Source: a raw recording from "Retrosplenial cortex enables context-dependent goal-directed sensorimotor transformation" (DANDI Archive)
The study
Thirsty head-fixed mice learn to lick for water within 1 s of a 3 ms whisker deflection, but only while one of two background noises plays; the noises alternate every 20 trials. Licking after a 10 ms tone is always rewarded. The authors ask how context changes the flow of cortical activity from sensation to movement.

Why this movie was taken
It is one excerpt of many sessions, not chosen for its content. Widefield fluorescence through the cleared skull shows the left dorsal cortex of an awake mouse; single cells are not resolved. The marker is jRGECO1a (mouse line inferred): brighter means more neuronal population calcium, but blood volume and movement also alter brightness. One dF/F panel, each pixel's 25th percentile subtracted, black -3.1% to white +7.4%; no haemodynamic, motion or bleaching correction. Anterior is right, lateral up, midline along the bottom; the top right corner is outside the brain. Pixels are given as 27.8 µm. 200 frames, 0.15 s apart (15 raw frames averaged), 0 to 29.85 s. Pink noise (whisker not rewarded): whisker deflection at 2.9 s, no-stimulus trials at 11.3 and 21.4 s, no lick response in any; other movements are not listed.

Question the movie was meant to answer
Does cortical brightness change around the unrewarded whisker deflection or at other times, and where?

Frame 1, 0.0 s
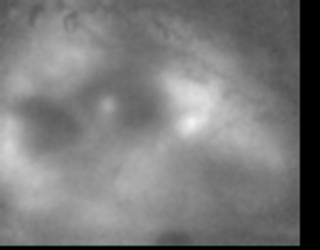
The left dorsal cortex of an awake, thirsty mouse is engaged in ongoing activity 2.9 s before the whisker deflection. Excitatory and inhibitory neurons here form linked sensory and motor maps. Calcium enters neurons when they fire, so jRGECO1a reports local population activity, halving in roughly 0.1–0.4 s once firing stops [PMC6181368] and mixed with blood-volume and movement effects.

From other work, a whisker deflection travels through brainstem and thalamus to the contralateral barrel cortex in the posterolateral part of this field, then quickly to secondary somatosensory and whisker motor cortex. When licking follows, frontal and tongue-jaw motor areas join in. Pink noise makes this whisker stimulus unrewarded, so the test is whether the sensory response stays confined or spreads toward movement areas.

The cortex is already unevenly active: the strongest signal, about 6% above each pixel's own low baseline, fills an anterior-lateral patch near the approximate atlas position of tongue and jaw somatosensory cortex. Almost as strong a signal (about 5%) occupies the posterior edge, probably visual cortex, and moderate signal lies posterolaterally near auditory cortex and extends frontally, while two intervening territories are quieter. A small isolated focus between them lies at the approximate atlas position of whisker somatosensory (barrel) cortex, though no map from this mouse confirms it. No stimulus explains this pattern; spontaneous activity or unlisted whisking, limb or face movement could, and one frame cannot separate these from haemodynamics.

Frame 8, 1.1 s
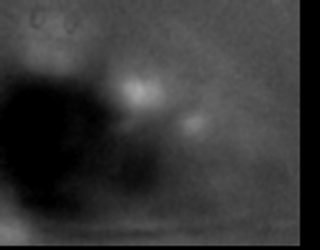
The cortex is reorganising its activity within fractions of a second, still before any whisker stimulus. The anterior-lateral patch shuts off almost at once while posterolateral cortex, near the atlas position of auditory cortex, rises to about 6% and stays raised for half a second; the noise plays throughout, so its onset does not explain this. Small lateral and frontal foci then switch on. By 0.8 s the patch's medial focus reignites, and at 0.9 s the whole anterior-lateral band fires strongly before collapsing from about 6.5% to near baseline in one 0.15 s step. The same outline and focus return each time, so these are probably fixed, interconnected sensorimotor territories, chiefly tongue-jaw by position, recruited together, perhaps by a brief face or limb movement.

The posterior cortex, probably visual and neighbouring association areas, now falls below the display floor, beneath its own usual low level. This could be a brief synchronised silence as in quiet wakefulness. The signal can follow such a pause: jRGECO1a halves in 0.11–0.18 s in transgenic neurons [PMC6181368], and the baseline here is a low percentile of ongoing activity, not zero firing. Tissue outside the brain stays flat, so illumination is an unlikely cause, and a calcium-insensitive recording of another mouse in this task shows no single step larger than about 2%, so blood or motion alone is unlikely too. Spontaneous swings this large mean a whisker response must be judged by timing and location, not brightness alone.

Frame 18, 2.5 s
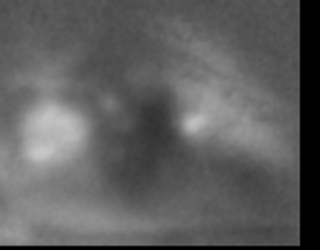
The posterior cortex comes out of its silence and then fires strongly, with no stimulus yet delivered. Calcium there climbs from below the display floor to an ordinary level by about 1.8 s, rises modestly by 2.2 s, and at 2.5 s fills a sharply bounded, rounded territory inside the formerly quiet zone, probably primary visual cortex. This could be rebound, with recovered local circuits recruiting one another after a synchronised pause, but a change in arousal or movement could also drive it.

The anterior-lateral sensorimotor band keeps its own rhythm: it fires strongly at 1.4 and 2.1 s, drops within 0.15 s each time, and partly reactivates at 2.5 s around the same medial focus. This recurrence fits repeated recruitment of one network, perhaps by small movements. Because regions change in opposite directions, a uniform illumination shift cannot explain the pattern, though motion still might. The whisker stimulus will therefore reach an already active cortex.

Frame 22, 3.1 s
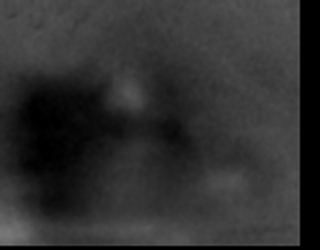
The whisker deflection at 2.9 s is followed by a probable sensory response. At 3.0 s a compact central-lateral focus, close to the atlas position of barrel cortex, becomes the most active site (about 6%), together with a frontomedial focus (about 5%), plausibly whisker motor cortex. Known thalamocortical input and barrel-to-motor projections could link them. In other calcium recordings of this task, the barrel position rises in the same 0.15 s interval after every deflection examined, and it does not in a calcium-insensitive mouse, so the timing fits an evoked response. However, a similar but weaker pair, with its focus slightly more lateral, fires at 2.7 s, before the stimulus, so spontaneous activity or self-generated whisking can recruit this circuit too. One trial cannot separate evoked from ongoing activity.

The anterior-lateral sensorimotor band fires at 2.9 s but fades as the pair peaks, so that band shows no sustained recruitment. A midline strip, probably retrosplenial cortex, also brightens at 3.0 s, so the activity is not purely local.

By 3.1 s the cortex dims broadly, and posterior cortex, already fading before the stimulus, falls below the display floor; the barrel focus remains only slightly above its surroundings. Tissue outside the brain does not dim, so this is not a change of illumination. Inhibition or another synchronised silence could contribute, but an earlier silence came without a stimulus, so the pause may also be spontaneous.

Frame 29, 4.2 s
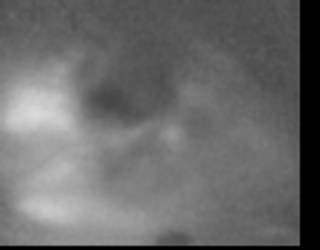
Barrel cortex probably fires a second, wider burst at 3.3 s, about 0.4 s after the deflection. The site that stayed faintly active through the dimming expands into a compact territory at the display ceiling, more than twice the area strongly active at 3.0 s. Its frontomedial partner, plausibly whisker motor cortex, brightens less than it did at 3.0 s (about 4% against 5%), so the two areas do not scale together. The signal therefore does not simply decay after a first response. Direct thalamic input normally arrives within tens of milliseconds, and the late depolarisation seen in barrel cortex of trained mice falls mainly at 0.05–0.25 s, larger when the mouse licks [PMC4915810]; this burst is later still, so rebound from the dim phase or self-generated whisking is as plausible as recurrent sensory activity.

Activity does not stay confined: by 3.5 s it occupies more anterior sensorimotor cortex, frontal cortex and a posterolateral site near the atlas position of auditory cortex, which alone remains prominent at 3.6 s. No lick response was recorded, so frontal recruitment here is not a lick signature.

Part of barrel cortex then falls below its neighbours at 3.8–4.1 s, consistent with inhibition or calcium decay. Posterior, probably visual, and posteromedial cortex rise abruptly at 4.2 s, resembling the earlier unstimulated rebound.

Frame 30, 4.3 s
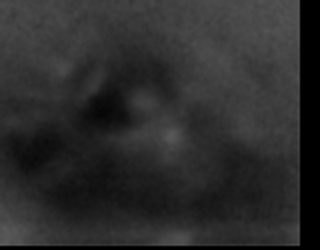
The posterior and medial cortex abruptly loses the activity that had just appeared there. The probable visual territory and the posteromedial band, prominent at 4.2 s, fall below their usual low level within one 0.15 s step, as does much of frontomedial cortex, while lateral cortex dims less. The rise was therefore a brief surge, not a sustained rebound. A shared pause in firing, driven by recurrent inhibition or withdrawn thalamic and arousal input, could explain it. The drop, from nearly 5% to about –2% in probable visual cortex, is steep even for jRGECO1a, but the baseline is not zero firing, so a pause can carry the signal below it. A small midline spot that carries no cortical signal stays nearly constant and only looks brighter against its dimmed surroundings; this argues against a change in illumination, while blood or motion could still add a little.

Part of probable barrel cortex sinks nearly to the display floor, below its own baseline, so its ongoing activity probably paused as well. A focus just anterior stays slightly above its neighbours. Coming 1.4 s after the deflection, and resembling pre-stimulus silences, this drop is probably not whisker-evoked.

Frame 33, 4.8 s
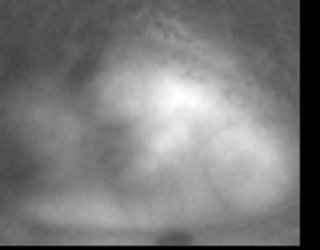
The cortex recruits its sensorimotor network in two surges, the second much wider. At 4.5 s the focus that had stayed faintly active, in or just anterior to barrel cortex, fires strongly while frontomedial and midline, probably retrosplenial, cortex rise moderately. At 4.7 s most of this falls away, leaving a posterior patch, probably visual, modestly active. By 4.8 s activity fills the anterior-lateral band, near tongue-jaw sensorimotor cortex, and frontal motor cortex, peaking anterior to the 4.5 s focus, and retrosplenial cortex rejoins.

Coming 1.9 s after the deflection, the broad surge is probably not a direct whisker response. Spontaneous whisking, face or limb movement, or arousal could engage these connected areas together; the movie lists none.

The rise, fall and rise within 0.3 s show that this network can be switched on and off several times a second. The midline spot stays nearly constant, looking dark only because the cortex around it brightens, so illumination does not drive the surges, and the changing regional patterns favour neural activity.

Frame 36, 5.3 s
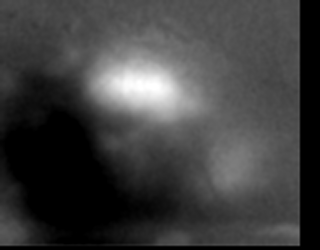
Probable barrel cortex and adjoining anterior somatosensory cortex fire a compact burst without a new whisker deflection, while posterior cortex falls silent again. The broad surge first breaks up: at 5.0 s the anterior-lateral band and frontal cortex fade as a posteromedial territory, probably retrosplenial or medial visual, brightens. By 5.1 s only weak activity remains in small lateral and central foci and a diffuse medial area. Then, within 0.15 s, the lateral patch reaches the display ceiling, posterior to the 4.8 s peak but slightly anterior to the foci that followed the deflection, with a modest frontomedial site, plausibly whisker motor cortex.

This pairing resembles the 3.0 and 3.3 s patterns but comes 2.4 s after the deflection, so spontaneous activity or self-generated whisking probably drives it. It weakens the case that the 3.3 s burst was whisker-evoked.

Visual and posteromedial cortex drop below the display floor, perhaps through a synchronised pause. The midline spot keeps its usual level and merely stands out against them, so this is a loss of cortical signal, not of light.

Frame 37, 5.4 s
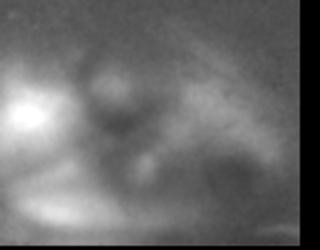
The cortex shifts its activity from whisker-related somatosensory areas to posterior areas within one 0.15 s step. Posterior cortex leaves its silence and fires in two separate territories: a compact focus at the display ceiling, probably visual cortex, and a weaker posteromedial band, probably retrosplenial or medial visual cortex. Meanwhile, the barrel burst shrinks to a faint remnant at its posterior edge and its frontomedial partner falls below its neighbours. The anterior-lateral band and a small central focus become weakly active.

This third posterior switch from silence to activity again fits rebound after a synchronised pause, with arousal or movement as alternatives. At 2.5 s after the deflection, it is probably not whisker-evoked.

The swing, from below –3% to more than 5%, far exceeds the single-step changes of up to about 2% seen in a calcium-insensitive mouse, and the midline spot hardly changes. The strongest focus also lies at the edge of the formerly silent zone, not its centre, so the pattern is not a simple inversion. All three favour regional neural activity.

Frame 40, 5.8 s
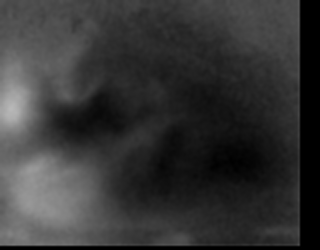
The cortex passes activity from posterior areas into central sensorimotor cortex, then most of it falls silent except the back. The probable visual focus weakens and contracts toward the posterior edge, while at 5.6 s a curved strip links the site of the faint barrel remnant to the anterior-lateral band. By 5.7 s a central patch, probably limb somatosensory-motor cortex, peaks medial and posterior to that band, with modest frontomedial activity. This could be a travelling wave through local and long-range connections, or sequential recruitment by a small limb or body movement.

Cortex between the visual and central foci dims first. At 5.8 s central, frontal and lateral cortex drop toward the display floor, while the posterior-edge and posteromedial patches remain active. Earlier silences centred on posterior cortex, so these pauses do not belong to one fixed area. Shared inhibition or lost arousal drive could explain them; the midline spot and the tissue outside the brain stay nearly constant through the drop, so illumination does not.

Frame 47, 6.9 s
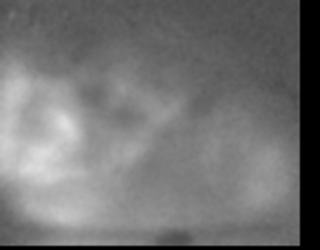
The cortex hands activity back and forth between sensorimotor and posterior areas, then holds a posterior pattern. At 6.0 s the central patch, probably limb sensorimotor cortex, fires with the anterior-lateral band and a small focus plausibly in barrel cortex, while posterior cortex falls below its usual low level. By 6.2 s posterior territories recover as the band fades, and most activity weakens at 6.3 s.

At 6.5 s the central site fires again at the display ceiling, spreading medially, but now with posterior cortex and without the band; by 6.6 s it is already weakening. The same neurons' neighbourhood thus joins different partners, perhaps during different movements or spontaneous network states. It collapses by 6.8 s, yet bright patches around a dimmer posterior centre last from 6.5 to 6.9 s, probably in primary and higher visual areas. The centre fills in slowly, from about 2% to 4%, as the surround eases.

The surround holds about 5% for nearly half a second, several times the indicator's half-decay in transgenic neurons [PMC6181368], so it needs continued firing, and a uniform illumination change cannot explain the central loss beside it. At 3.1 to 4.0 s after the deflection, with no listed stimulus, this is probably ongoing activity; motion and blood effects remain possible.

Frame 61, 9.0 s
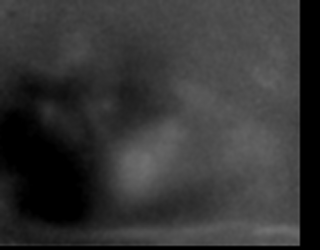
Lateral somatosensory and frontomedial cortex, plausibly whisker motor, are recruited together twice more without a stimulus, and then posterior cortex falls into deep silence. As the posterior pattern fades, a lateral focus appears at 7.2 s, the anterior-lateral band follows at 7.4 s, and by 7.7 s a strong patch between barrel and tongue-jaw cortex is paired with a frontomedial site. This collapses at 7.8 s. The band then fires separately at 8.0–8.1 s, leaving central-lateral cortex below its neighbours at 8.2 s while probable visual cortex stays active. A compact focus in or just anterior to barrel cortex fires at 8.7 s with a weaker frontomedial partner.

At 4.8 and 5.8 s after the deflection, these bursts probably reflect self-generated whisking, face movement or spontaneous network activity, further weakening a whisker-evoked reading of 3.3 s. Posterior cortex stays moderately active at 8.7 s, so such bursts do not require posterior silence.

By 9.0 s probable visual cortex is below the display floor and barrel cortex is dim, while the central site, quiet at 8.7 s, becomes modestly active. Synchronised inhibition could contribute; thin, curved, stationary lines at 7.7–8.6 s are probably vessels, so blood or slight movement also shapes the signal there.

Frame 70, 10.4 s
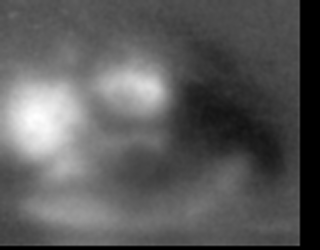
Probable barrel cortex fires repeatedly without a listed stimulus, then posterior cortex joins it. After weak central activity at 9.3 s, a compact focus in or just anterior to barrel cortex and a weaker frontomedial partner, plausibly whisker motor cortex, appear at 9.4 s. At 9.6 s the focus is weaker and joined by a nearby anteromedial site, probably limb somatosensory cortex. By 9.8–9.9 s the burst spreads widely at the display ceiling, and it stays strong with its frontal partner at 10.2 s. A bout of self-generated whisking could sustain this; in other mice whisking activity in barrel cortex depends on thalamic and secondary somatosensory input, while silencing motor-cortex input leaves it unchanged [PMC10860602]. Spontaneous network activity remains possible. Coming 6.5–7.3 s after the deflection, such bursts show again that a strong barrel signal need not be whisker-evoked.

Probable visual cortex, below the display floor at 10.2 s, fires strongly within 0.15 s, with a weaker posteromedial band, while barrel cortex remains active and the anterior-lateral band dims. Rebound or arousal could contribute. So large a single step is unlikely to be blood or motion alone, and the persisting barrel patch argues against a simple field-wide inversion.

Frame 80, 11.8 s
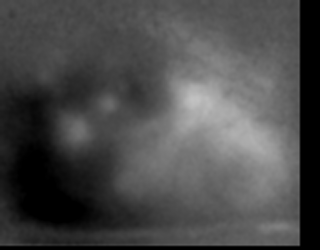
The cortex moves its activity from posterior and barrel areas to anterior sensorimotor cortex, and a no-stimulus trial at 11.3 s serves as a control. Probable visual cortex shuts off at its core first, leaving weaker activity around it at 10.7 s. By 10.8 s the barrel burst is an oblique strip ending in a strong central focus, probably limb sensorimotor cortex. Posterior cortex fires broadly again at 11.0–11.3 s.

The anterior-lateral band, low until then, sinks to the display floor at 11.3 s and fires at about 4% one step later. By 11.6 s frontal, posteromedial and central sites have joined, and a small focus lights up almost exactly at the atlas position of barrel cortex, reaching about 5%, more than the same position reached at 3.0 s. No whisker was deflected, so spontaneous movement or arousal can recruit barrel cortex and its anterior partners together, and similar spread after 3.3 s need not be sensory. The midline spot stays nearly constant through this surge, though thin vessel-like lines suggest that blood or motion adds a little.

At 11.8 s visual and posteromedial cortex fall below the display floor, perhaps in a synchronised pause, while the anterior-lateral band and frontal cortex stay active, arguing against a uniform illumination change.

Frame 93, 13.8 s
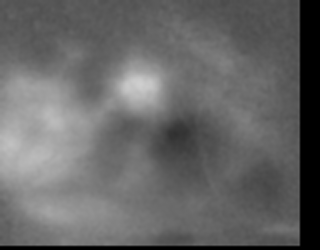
Posterior cortex flickers between silence and activity while the anterior-lateral band fires, and then probable barrel cortex ignites without a listed stimulus. At 12.2 s a silence reaches barrel cortex too, sparing only a weakened band and a rounded central territory, probably limb sensorimotor cortex, but it lasts one step: by 12.3 s posterior cortex and the band are both active. At 12.6–12.8 s the band, near tongue-jaw cortex, fires at 6% or more, and at 12.8 s nearly all posterior cortex drops below the display floor beside it, in one of the widest silences so far. The mouse may be moving its mouth or forelimb, but no movement is listed.

Both fade at 12.9 s, leaving a faint arc at the barrel site. By 13.2 s that site, slightly anterior of the atlas position, is at the display ceiling with a frontal partner, plausibly whisker motor cortex. At 13.4 s the burst extends anteromedially as probable visual cortex switches on broadly in one step; visual activity shrinks to a compact focus at 13.5 s and broadens again by 13.8 s as the barrel patch shrinks and the frontal site fades.

This repeats the barrel-then-posterior order of 9.9–10.4 s, perhaps reflecting a whisking bout with rising arousal, or a spontaneous network sequence. At 10.3 s after the deflection, it is another strong barrel burst that is probably not whisker-evoked.

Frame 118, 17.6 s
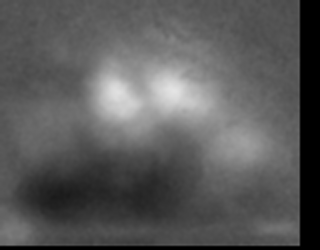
The cortex passes activity through several regional partnerships without a listed stimulus, ending in a split somatosensory burst. Probable visual cortex fires at about 7% at 14.1 s and gives way at 14.3 s to a focus in or near barrel cortex. At 14.4 s the posteromedial band, probably retrosplenial or medial visual cortex, reaches the display ceiling as activity spreads into central cortex. One step later the anterior-lateral band takes over at about 7% while barrel cortex sinks below its baseline. This fades by 15.0 s. At 15.3–15.6 s probable visual cortex and the band, with its medial focus, fire together while the barrel-to-frontomedial territory between them drops, perhaps through shared inhibition. Posterior activity weakens briefly at 15.9 s and then persists through 17.0 s.

Barrel cortex builds up from 17.1 s, and by 17.6 s two foci flank the 13.8 s patch, the posterior one near the atlas position of barrel cortex, with a frontal partner, plausibly whisker motor cortex. Earlier "barrel" bursts may therefore have included neighbouring face or limb cortex. Whisking with face or limb movement could recruit these sites together, 14.7 s after the deflection. Posteromedial cortex is now about 2% below baseline while visual cortex stays slightly above it, so these posterior areas can separate. Fine vessel-like texture over lateral cortex at 15.6 and 17.6 s suggests motion or blood contributes.

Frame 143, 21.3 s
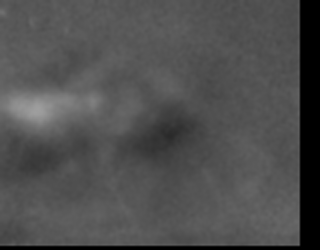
The cortex recruits barrel and posteromedial areas together, then posterolateral and central sites in turn, before settling just ahead of the no-stimulus trial at 21.4 s. The split pair merges into a single focus at 17.9 s as the anterior-lateral band sinks to about –3%. At 18.0–18.1 s barrel cortex fires its strongest unstimulated burst yet at the atlas position, about 6%, matching the 3.3 s burst. The posteromedial band, probably retrosplenial or medial visual cortex, goes from near baseline to close to the display ceiling, and frontomedial cortex joins, while a rounded central territory stays much less active.

Barrel activity drops at 18.3 s, and at 18.8–19.4 s a posterolateral site, probably auditory cortex by position, peaks above 6% with barrel cortex near baseline. No change of sound is listed, so a noise made by the mouse or spontaneous activity could drive it. Nearly all cortex dims for one step at 19.7 s. At 20.1 s the rounded central territory fires almost alone, while lateral cortex is quiet. Its matching position suggests a fixed functional area, probably limb or trunk sensorimotor cortex, perhaps engaged by a body movement.

By 21.3 s only a moderate posterior-edge patch remains, probably lateral visual cortex, with a weak extension toward barrel cortex. The coming trial therefore starts from a calmer cortex than the whisker trial did.

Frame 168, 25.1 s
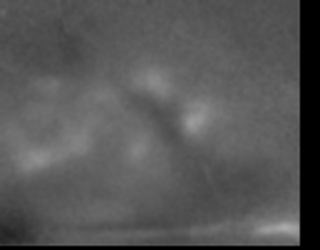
Probable barrel cortex and its frontomedial partner, plausibly whisker motor cortex, activate together and then dim with most of the cortex, without a whisker deflection. Probable visual cortex is active from 21.5 s, while central and anterior-lateral cortex dip briefly at 21.8 s. At 21.9 s, 0.5 s after the no-stimulus trial began, the pair is moderately active, and by 22.2 s a focus of about 4% lies at the atlas position of barrel cortex itself. The weaker pairing arrives at nearly the same delay as the 3.3 s burst, so that burst's timing alone cannot show it was whisker-evoked.

At 22.5 s the barrel site is at the display floor as almost the whole field dims. Barrel cortex stays about 1% low until 23.3 s, recovers at 23.4–23.7 s and dips again at 23.9 s. The anterior-lateral band, near tongue-jaw cortex, meanwhile fires at about 6% at 23.4 s and collapses in one step. Inhibition could hold barrel cortex down; dilated vessels absorbing more light fit the slow part but not the interruption.

By 24.4 s a strong surge joins barrel, anterior-lateral, frontomedial and central cortex, perhaps during movement or arousal. At 25.1 s it has broken into small foci, with a posterior arc. Streaking along the midline at 23.9 and 25.1 s suggests blood or motion contributes there.

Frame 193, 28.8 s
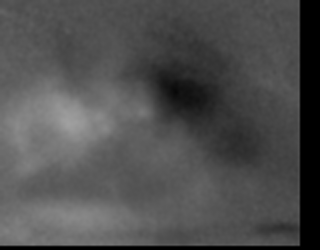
The cortex plays out another barrel and posterolateral sequence without a listed stimulus, ending with anterior sensorimotor cortex dim. After the anterior-lateral band fires at 25.4 s, barrel activity of a few percent at 25.5–25.8 s grows by 26.3 s into a burst near the display ceiling in probable barrel cortex and just anterior to it, amid widespread brightening. A posterolateral site, probably auditory cortex by position, rises with it and peaks first, at 26.0 s, then flares alone to about 7% at 26.9 s as barrel cortex sinks. The two areas are therefore partly co-active, not a simple relay, and their pairing is not specific to a whisker stimulus. Self-generated whisking, its sound, or spontaneous activity could drive it.

Barrel cortex fires again at 27.4 s. At 27.8 s weak activity rings a dimmer barrel core, perhaps through local inhibition or depression there, and a small burst returns just anterior to it at 28.1 s. The anterior-lateral band wavers around baseline, rising at 27.9 and 28.4 s, and drops to about –2% only at 28.8 s, while visual and posteromedial cortex stay moderately active. This late, single-step fall fits a pause in local firing better than a slow vascular aftermath of the 26.3 s burst.

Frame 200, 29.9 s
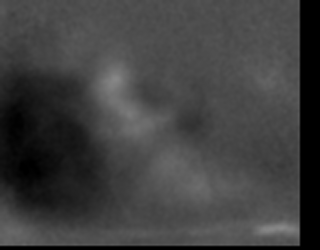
The cortex swaps partners once more: posterior cortex goes silent while probable barrel cortex and then the anterior-lateral band fire. The barrel site activates briefly at 28.9 s as visual cortex stays moderately active, so the two again coexist. The anterior-lateral band stays about 2% below baseline until 29.1 s and recovers in one step, consistent with resumed firing. By 29.4 s posterior, barrel and central cortex have dimmed together, perhaps in a shared pause. Barrel cortex alone fires again at 29.6 s in a curved strip, and at 29.7 s the anterior-lateral band joins for one step, consistent with a whisking-then-face-movement sequence or spontaneous network activity. By 29.9 s weak activity extends frontomedially while visual cortex nears the display floor.

The midline spot keeps its usual level as posterior cortex darkens around it, so illumination does not explain the final silence; blood or motion may still add a smaller part.

Barrel bursts thus recur to the end, 27 s after the deflection. Brightness did rise after it, but this single trial cannot separate a whisker response from ongoing activity.

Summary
Linked sensory and motor areas of the left dorsal cortex take turns being active, in recurring partnerships. jRGECO1a reports their summed calcium, mixed with blood-volume and movement effects. Before the deflection (0–2.7 s), the anterior-lateral band, near tongue-jaw sensorimotor cortex, fired repeatedly, while posterior, probably visual, cortex fell silent and recovered. After the deflection at 2.9 s, probable barrel and frontomedial, plausibly whisker motor, cortex brightened at 3.0 s. The cortex dimmed at 3.1 s, then barrel cortex burst more widely at 3.3 s and activity spread anteriorly and posterolaterally. Nearly the whole field dimmed at 4.3 s. Bursts in or just anterior to barrel cortex returned without a deflection at 5.3, 9.9, 13.2, 18.1 and 26.3 s. Posterior cortex sometimes followed them (10.4, 13.4 s), and sometimes was active largely without barrel cortex (6.9 s); a posterolateral site, probably auditory cortex, flared on its own at 18.9 and 26.9 s. The same areas kept changing partners to the end, when posterior cortex was silent beside a weak barrel-to-central strip (29.9 s). Whisking, other movement, arousal or spontaneous network activity could drive these changes.

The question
The movie answers partly. Brightness does change after the unrewarded deflection: probable barrel cortex rises by 4% and frontomedial cortex with it at 3.0 s, barrel cortex more widely at 3.3 s, and activity reaches anterior sensorimotor, frontal and posterolateral cortex by 3.5 s. The 3.0 s rise is the likelier evoked part: in four other calcium recordings of this task the barrel position rose in the same 0.15 s interval after all six deflections, and it did not in a calcium-insensitive mouse. The cause of the 3.3 s burst is open. Brightness also changes just as strongly at other times across sensorimotor, visual and posteromedial cortex: a similar pair was weakly active at 2.7 s, barrel cortex reached about 6% with no deflection at 18.1 s, and it lit up soon after both no-stimulus trials (5% at 11.6 s, 3–4% at 22.2 s). With one trial, unlisted movements and no haemodynamic or motion correction, evoked and ongoing activity cannot be separated for certain, nor can a context effect be tested.

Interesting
1. Barrel-region and frontomedial cortex rise and fall together through the clip (correlation 0.74, still 0.60 after removing the field average), with and without a deflection. This could reflect self-generated whisking or intrinsic coupling. I am fairly confident of the pairing, but not of its cause. Whisker video, then silencing either area, would test this.

2. Posterior cortex switches from deep silence to strong activity within 0.15 s (5.3–5.4, 10.2–10.4 s), and this clip fluctuates faster than another clip of the same mouse. Tissue outside the brain and a midline spot stay nearly constant, and single steps in the calcium-insensitive mouse never exceed about 2%, so illumination, blood or motion alone is unlikely; the indicator can halve in 0.11–0.18 s in transgenic neurons [PMC6181368]. I am fairly confident of a neural cause, perhaps rebound after a synchronised pause. Haemodynamic correction, local electrodes and pupil video would test it.

3. Posterior activity can surround a dimmer centre that fills in later (6.5–6.9 s), and the visual core can shut off before its surround (10.7 s). Primary and higher visual areas may therefore be recruited separately. The ring is clear, but the area assignment is uncertain. Retinotopic mapping in the same mouse, with raw-rate imaging, would test it.

